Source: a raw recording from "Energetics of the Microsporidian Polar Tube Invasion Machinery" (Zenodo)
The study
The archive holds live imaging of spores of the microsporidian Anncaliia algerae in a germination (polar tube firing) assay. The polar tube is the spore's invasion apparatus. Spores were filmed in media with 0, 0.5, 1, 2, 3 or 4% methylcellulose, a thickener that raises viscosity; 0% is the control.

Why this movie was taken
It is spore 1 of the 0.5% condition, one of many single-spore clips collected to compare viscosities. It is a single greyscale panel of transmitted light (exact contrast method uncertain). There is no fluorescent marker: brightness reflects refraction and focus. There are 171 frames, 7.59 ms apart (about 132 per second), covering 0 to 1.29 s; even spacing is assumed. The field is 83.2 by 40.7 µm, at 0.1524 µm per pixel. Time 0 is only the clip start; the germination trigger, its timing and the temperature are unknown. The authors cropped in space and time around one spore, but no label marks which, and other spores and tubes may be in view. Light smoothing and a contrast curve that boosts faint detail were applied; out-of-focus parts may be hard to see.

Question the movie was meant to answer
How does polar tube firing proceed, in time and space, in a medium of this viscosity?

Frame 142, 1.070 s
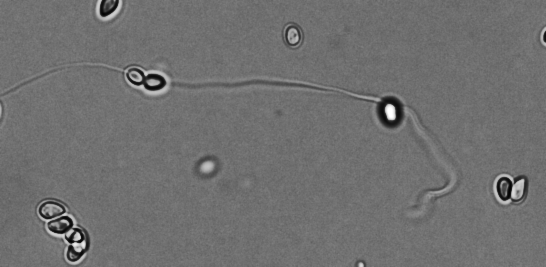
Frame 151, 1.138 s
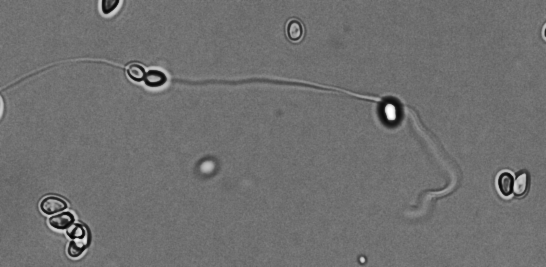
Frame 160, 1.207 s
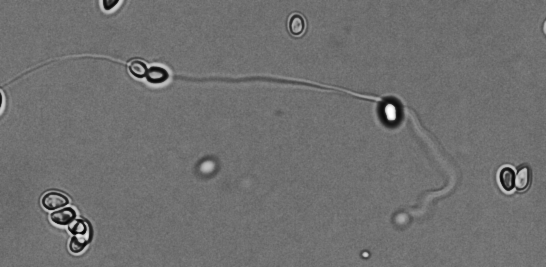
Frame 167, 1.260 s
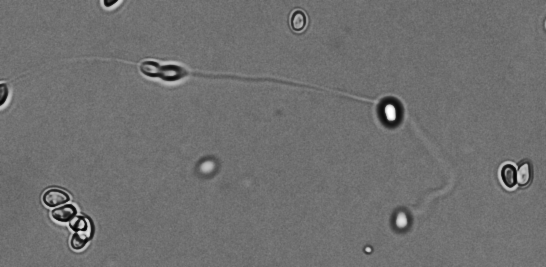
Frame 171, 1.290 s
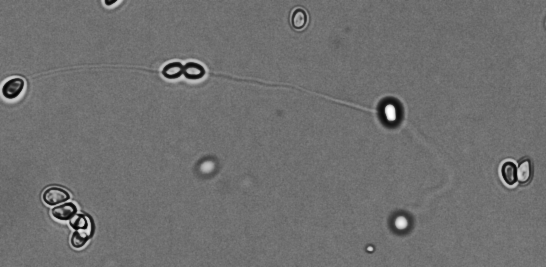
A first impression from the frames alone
Release looks two-phase: a faint round body first, then a bolder elongated body as the tube recoils fastest. Seen: at 1.207-1.214 s the body is round and faint. By 1.252 s it is a brighter elongated bar, at 1.260 s an oval, and by 1.290 s a circle with a strong rim. The strongest pull on the pair and the strongest tube fading fall near 1.252-1.267 s, some 45 ms after the body first appears. Inference: a first part may exit under residual pressure, and elastic contraction of the tube may then squeeze out the rest. The recoil would be part of the delivery mechanism and not merely its aftermath. Sinking of the body in depth could mimic growth.

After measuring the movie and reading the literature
Parasite cargo exits in steps as tube recoils
In three of four filmed releases by one microsporidian species, a small drop appeared at the tube tip, was briefly elongated as more seemed to join it, and then rounded up around the time the tube recoiled; whether the recoil helps push the cargo out is untested, and one of the films speaks against it.

First, what could not be tested: whether the recoil pushes cargo out. That needs labelled cargo and faster frames. The timing evidence is mixed, and the main movie speaks against recoil delivering the bulk.

A microsporidian infects by firing a long thin tube and passing its contents through it. The finding says the contents leave in two parts and that tube recoil may squeeze out the second.

The stepped appearance is real in the main movie. A round body appears at frame 160, keeps its size while gaining contrast, becomes a bar at 165-166, and is round by 168. This exceeds background noise, and no repeated frame or splice explains it. The stated timing is wrong: the spore pair moves fastest at frame 168, about 15 ms after the bar, and about three quarters of its movement follows frame 166, when the body with its halo was already about 88% of its last measured area.

Stepped release appears in three of four releases, all in 0.5% methylcellulose. In Spore 9, closest to focus, a small body forms, a bright neck enters from the tube, and the body stays elongated before filling and rounding. That inflow is hard to explain by sinking. About 62% of its final apparent volume arrives in the last four frames, during the fastest recoil; but volume is flat over the preceding frames while the spore already moves 0.9 um. Spore 3 shows a small body, a brief two-lobed form and rounding as the tube fades, yet about 40% of its apparent volume comes after the burst. Spore 8 is too defocused to judge. Continued outflow during recoil is therefore clear in one of four releases and partial in another.

Pressure from the spore with passive shortening fits all this at least as well. A 100 nm tube 100 um long holds only about 0.8 um3, so squeezing alone would need a distended tube or spore supply (inference; optical volumes are inflated).

The source paper describes two-stage movement of nuclei inside the tube and credits spore buckling. The nearest paper, PMC7526891, reports cargo emergence followed by tube shortening, only 3% at 3 s in this species; the proximal tube here shortens about 17% in view, a disagreement I cannot resolve, since slip, depth and time point differ. Cryo-ET in another species proposes wall contraction once cargo is ejected. What remains new is the brief elongated stage of the drop and its timing against recoil; Frixione 1992 could not be read and may contain it. It is a kinematic detail of a known process, not a demonstrated mechanism.

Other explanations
1. Sinking or defocus of a complete body: fits contrast rising at constant size in the main movie (160-164) and possibly all of Spore 8's growth; does not fit the neck-side inflow in Spore 9. About 15% as the main account. 
2. Continuous or pulsed outflow under spore pressure, with passive shortening as the tube empties: fits the bar preceding the burst in the main movie and the flat volume during recoil in Spore 9. About 55%, the best causal account, also untested. Inference: a 100 nm bore over 100 um holds about 0.8 um3, less than the roughly 2 um3 (blur-inflated upper bound) appearing late in Spore 9, so tube squeezing would need a distended tube or spore supply. 
3. Tube contraction squeezes out the last part: fits late filling in Spore 9. About 20%. 
4. Tumbling of an elongated drop or tugging by the tube: main-movie bar only, about 10%. Tugging is weak because the bar precedes the fastest pull. 
5. Two nuclei leaving in turn: untested; needs a DNA dye. It concerns what the second portion is and is compatible with 2 or 3.

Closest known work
NEAREST: PMC7526891 (opened): same species; cargo emergence as phase 3, expelled cargo approximately circular, nuclei pause in the tube in all seven movies, tube shortens after ejection (3% for A. algerae at 3 s). Left as new: the brief elongated stage of the drop and its frame-by-frame timing against recoil. My 17% shortening of the proximal tube in one movie disagrees with the 3% and is unexplained (part of the tube, slip, depth, different medium and time point). 
PMC10942582 (opened): two-stage nuclear translocation attributed to spore buckling. 
PMC10931468 (opened; V. necatrix): wall stretches around cargo and contracts once sporoplasm is ejected; contraction as consequence. 
PMC10865828 (opened; N. bombycis): sporoplasm irregular at the tip, rounding over minutes. 
PMC10381864 (opened): review of the three phases. 
Frixione et al. 1992 (cited, not available): filament discharge and sporoplasm expulsion; may already describe this, unread.

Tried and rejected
Fixed-box contrast for Spore 3 failed because the body left the box; redone with tracked positions, where 155-157 remain unreliable (tube tip included). Spore 8 core segmentation in a check is void (wrong size range and threshold for the defocused body); only its images and a check contrast and displacement are used. Fixed centroid for Spore 9 mixed in another spore; replaced by the spore's lower edge. Main-movie volumes rejected as true volumes. Splice or repeat excluded by frame differences 149-171. 
Could processing make it? Single frames, no projection or averaging over time, so elongation is not a temporal average; exposure blur at 167 affects the fast-moving pair, but the bar at 165-166 precedes that. The asinh curve and smoothing inflate faint edges, so sizes and volumes are relative only. Cropping in time ends the main and Spore 9 clips before the drop and recoil settle, so final values, and the 62% and 88% fractions, are relative to the clip end.

